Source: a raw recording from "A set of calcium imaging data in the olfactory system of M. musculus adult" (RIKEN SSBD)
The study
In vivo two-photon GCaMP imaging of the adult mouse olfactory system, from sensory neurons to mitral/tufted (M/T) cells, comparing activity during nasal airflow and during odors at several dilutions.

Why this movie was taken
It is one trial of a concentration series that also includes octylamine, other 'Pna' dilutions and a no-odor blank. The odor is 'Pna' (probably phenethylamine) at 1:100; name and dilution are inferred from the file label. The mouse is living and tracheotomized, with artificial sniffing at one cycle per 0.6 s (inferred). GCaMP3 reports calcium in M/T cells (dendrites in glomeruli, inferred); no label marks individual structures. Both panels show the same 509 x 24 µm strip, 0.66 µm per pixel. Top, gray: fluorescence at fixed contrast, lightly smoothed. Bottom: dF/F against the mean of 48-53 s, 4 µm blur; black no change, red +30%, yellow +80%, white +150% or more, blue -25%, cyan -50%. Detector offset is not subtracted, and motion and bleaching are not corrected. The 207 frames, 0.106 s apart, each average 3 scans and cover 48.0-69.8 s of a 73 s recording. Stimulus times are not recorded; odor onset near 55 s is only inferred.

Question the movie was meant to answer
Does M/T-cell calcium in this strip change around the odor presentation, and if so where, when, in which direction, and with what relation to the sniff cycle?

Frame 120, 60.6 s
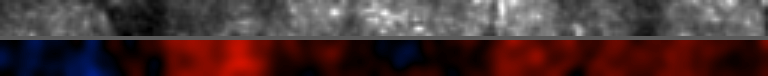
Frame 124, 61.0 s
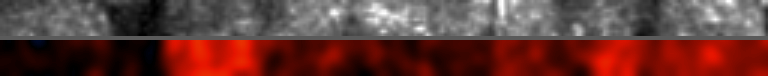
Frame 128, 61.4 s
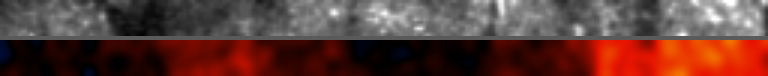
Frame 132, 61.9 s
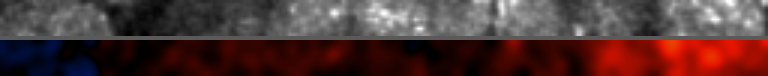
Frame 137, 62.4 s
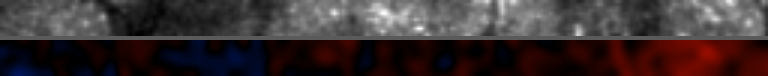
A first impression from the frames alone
Far-end M/T dendrites give their largest response as the strong glomerulus loses its drive. Frames: at 61.4-61.7 s the far end jumps to about 40-55% above baseline, two to three times its odor-period peaks. In the same sniff the strong glomerulus manages only about 15%, then reaches baseline by 62.2 s. The sharp inner border and steady landmarks argue against motion. From the notes: the burst recurs at nearly the same time at two weaker Pna dilutions and is absent in the blank. Established knowledge: M/T off responses, post-inhibitory rebound and synchronized external tufted-cell bursts all exist. Inference: it is a glomerulus-specific off or rebound event, which would mean these dendrites were excited and partly restrained during the odor. A late odor pulse, valve transient or solvent change could also produce it.

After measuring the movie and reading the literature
Weakly excited smell-bulb dendrites burst at odor end
In one mouse, a patch of smell-bulb output-cell dendrites that responded only weakly during an odor gave its biggest calcium burst in the single sniff when the odor was leaving, in all three trials with that odor and not in the one no-odor trial.

What cannot be tested here comes first: odor duration was not varied, valve times are unknown, and neither sensory terminals nor a block of inhibition is available. The event is seen; its cause is inferred.

Pna drives one glomerulus (columns 170-258) strongly for ten sniffs of 0.6 s. The far end, about 117 µm, is weakly excited meanwhile. In the eleventh sniff the strong glomerulus responds only partly and the far end gives its largest response. This holds in 3 of 3 Pna trials: sniff 11 ranks first of 36 in each, at 1.9-2.1 times the largest odor-period peak. It is absent in the one blank. Landmarks are steady, few pixels saturate and no frame repeats. Averaging three scans and blurring cannot place a burst at one site and one sniff in three recordings.

The single octylamine trial separates odor from recording time. Its driven glomeruli start and stop one sniff later, and the far-end maximum moves to sniffs 12-13 (0.17 against a plateau of 0.084±0.019). The rise is weaker and longer than with Pna, and hardly present in the part nearest the driven glomeruli. Octylamine also lowers the far end at first, then it recovers and overshoots. Either inhibition or loss of sensory drive could do this.

For Pna, I think release from inhibition is the likeliest cause, at about 45%: excitation and inhibition coexist, and inhibition fails first. No suppression below baseline supports this directly. A small first-sniff dip proved uninformative, since octylamine shows it in the same sniff before its odor arrives. A preferred-concentration account is disfavoured because comparable partial drive at onset gives no far-end response, 3 of 3, although the match is poor at 1:100. Sensory-neuron rebound remains open, as does a mechanical pulse acting together with odor. The burst returns to roughly the no-odor sniff phase, from a delay of about 50-70 ms during odor; this is below one frame and only suggestive.

M/T glomerular OFF responses, with release from inhibition proposed, are known in awake mice (PMC13066794). Juxtaglomerular OFF cells (PMC3578271) and M/T cells sensing decrements (PMC6397952) are known too. What I did not find in print is the OFF burst resolved to one or two sniffs in a site already excited by the odor. It rests on one mouse, one field and one trial per dilution. The source paper could not be read, and its Fig. 6 or S6 may plot these traces. Deciding tests: varied odor duration, terminal imaging here, and local GABA-receptor block.

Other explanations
1. Sensory neurons rebound, or odor antagonism lifts, in the nose (about 25%). For: M/T calcium cannot exclude it. Against: nothing direct.
2. Falling odor passes through a concentration these glomeruli prefer (about 15%). Against: at onset the strong glomerulus is as partly driven (peaks 0.27, 0.32, 0.34) as in sniff 11 (0.16, 0.26, 0.29), yet the far end gives -0.03 against 0.28-0.41, 3 of 3. Also, 81-fold dilution leaves the burst in the same sniff. Caveats: the 1:100 match is poor (0.27 vs 0.16), calcium decay adds to sniff 11, and the strong response is slightly larger at weaker dilutions (0.33, 0.39, 0.40), so labels may not reflect nasal concentration.
3. Valve, pressure or flow pulse (about 10%). Against: no burst in the blank, whose weak left-strip change (0.025 in sniffs 2-10; sniffs not independent) suggests, but does not prove, that a switch occurred. A pulse interacting with odor is not excluded.
4. Second odor pulse (about 4%). For: within sniff 11 the strong glomerulus does rise briefly (0.12 to 0.16; 0.18 to 0.26; 0.21 to 0.29). Against: that is its ordinary sniff modulation on a falling envelope, smaller than in every odor sniff.
5. Motion, focus, saturation, splicing or processing (about 1%): shifts of the main movie 0.1 pixel or less, saturation 2%, no repeated frames. Averaging 3 scans, blurring and region averaging can smear or shrink an event but cannot add one at a single site and sniff in 3 trials. The reference window only rescales dF/F.

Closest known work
Nearest, PMC13066794 (opened, passages and a 12,000-character section): two-photon imaging of M/T dendrites per glomerulus in awake mice; distinct glomeruli respond after odor offset, ON and OFF patterns are anticorrelated, release from odor-evoked inhibition is proposed. Same: compartment, OFF response, proposed cause. Left as new: a burst resolved to one or two artificial sniffs, in a site already excited by the odor.
- PMC3578271 (opened): juxtaglomerular OFF calcium responses whose latency follows odor duration. Differs: cell bodies of local neurons; has the duration test missing here.
- PMC6397952 (opened at passages): some M/T cells respond to concentration decrements across sniffs. Differs: spikes, concentration steps.
- PMC8127944 (opened at passages): keeps 1 s after the plume because inhibition can induce tufted-cell rebound. No such event analysed in the passages read.
- PMC8059884 (opened at passages): glutamate input to M/T dendrites, including slow return after offset; no offset burst in the passages read.

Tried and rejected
- Rejected: motion, repeated frames, saturation, display scaling; fixed recording-time event.
- Disfavoured: simple valve transient; simple concentration window.
- Withdrawn from my first draft: the first-sniff Pna dip as support for inhibition; the statement that driven glomeruli fall monotonically within sniff 11.
- Against or weak: octylamine's far-end odor mean does not differ from later sniffs (p=0.36), and its sniff 12 is only 1.8 SD above sniffs 2-10 because those include the early dip; the increase is clear only against the plateau. Its 592-630 part hardly rises (0.191 vs maximum 0.173). The map at the Pna burst time does not match in octylamine (-0.23), as expected from the one-sniff delay; at 62.4-64.5 s it does (0.75). At 1:900 the burst map differs from its own odor map (0.14; 0.73 and 0.82 in the other two). The blank's far end drifts down by about 0.06 and stays there. At 1:100 the middle and left strip also have their largest sniff mean in sniff 12, but small (about 0.05-0.07).
- Whether the far end is one or two glomeruli is unresolved: octylamine raises 592-630 while lowering 672-755, but bleed from the bright neighbour could do this.
- Very large lags in a check are fit failures; its crashed motion part was rerun in a check. No match for offset terms in PMC4219419, PMC11908152, PMC6597857; PMC4633092 unreadable.

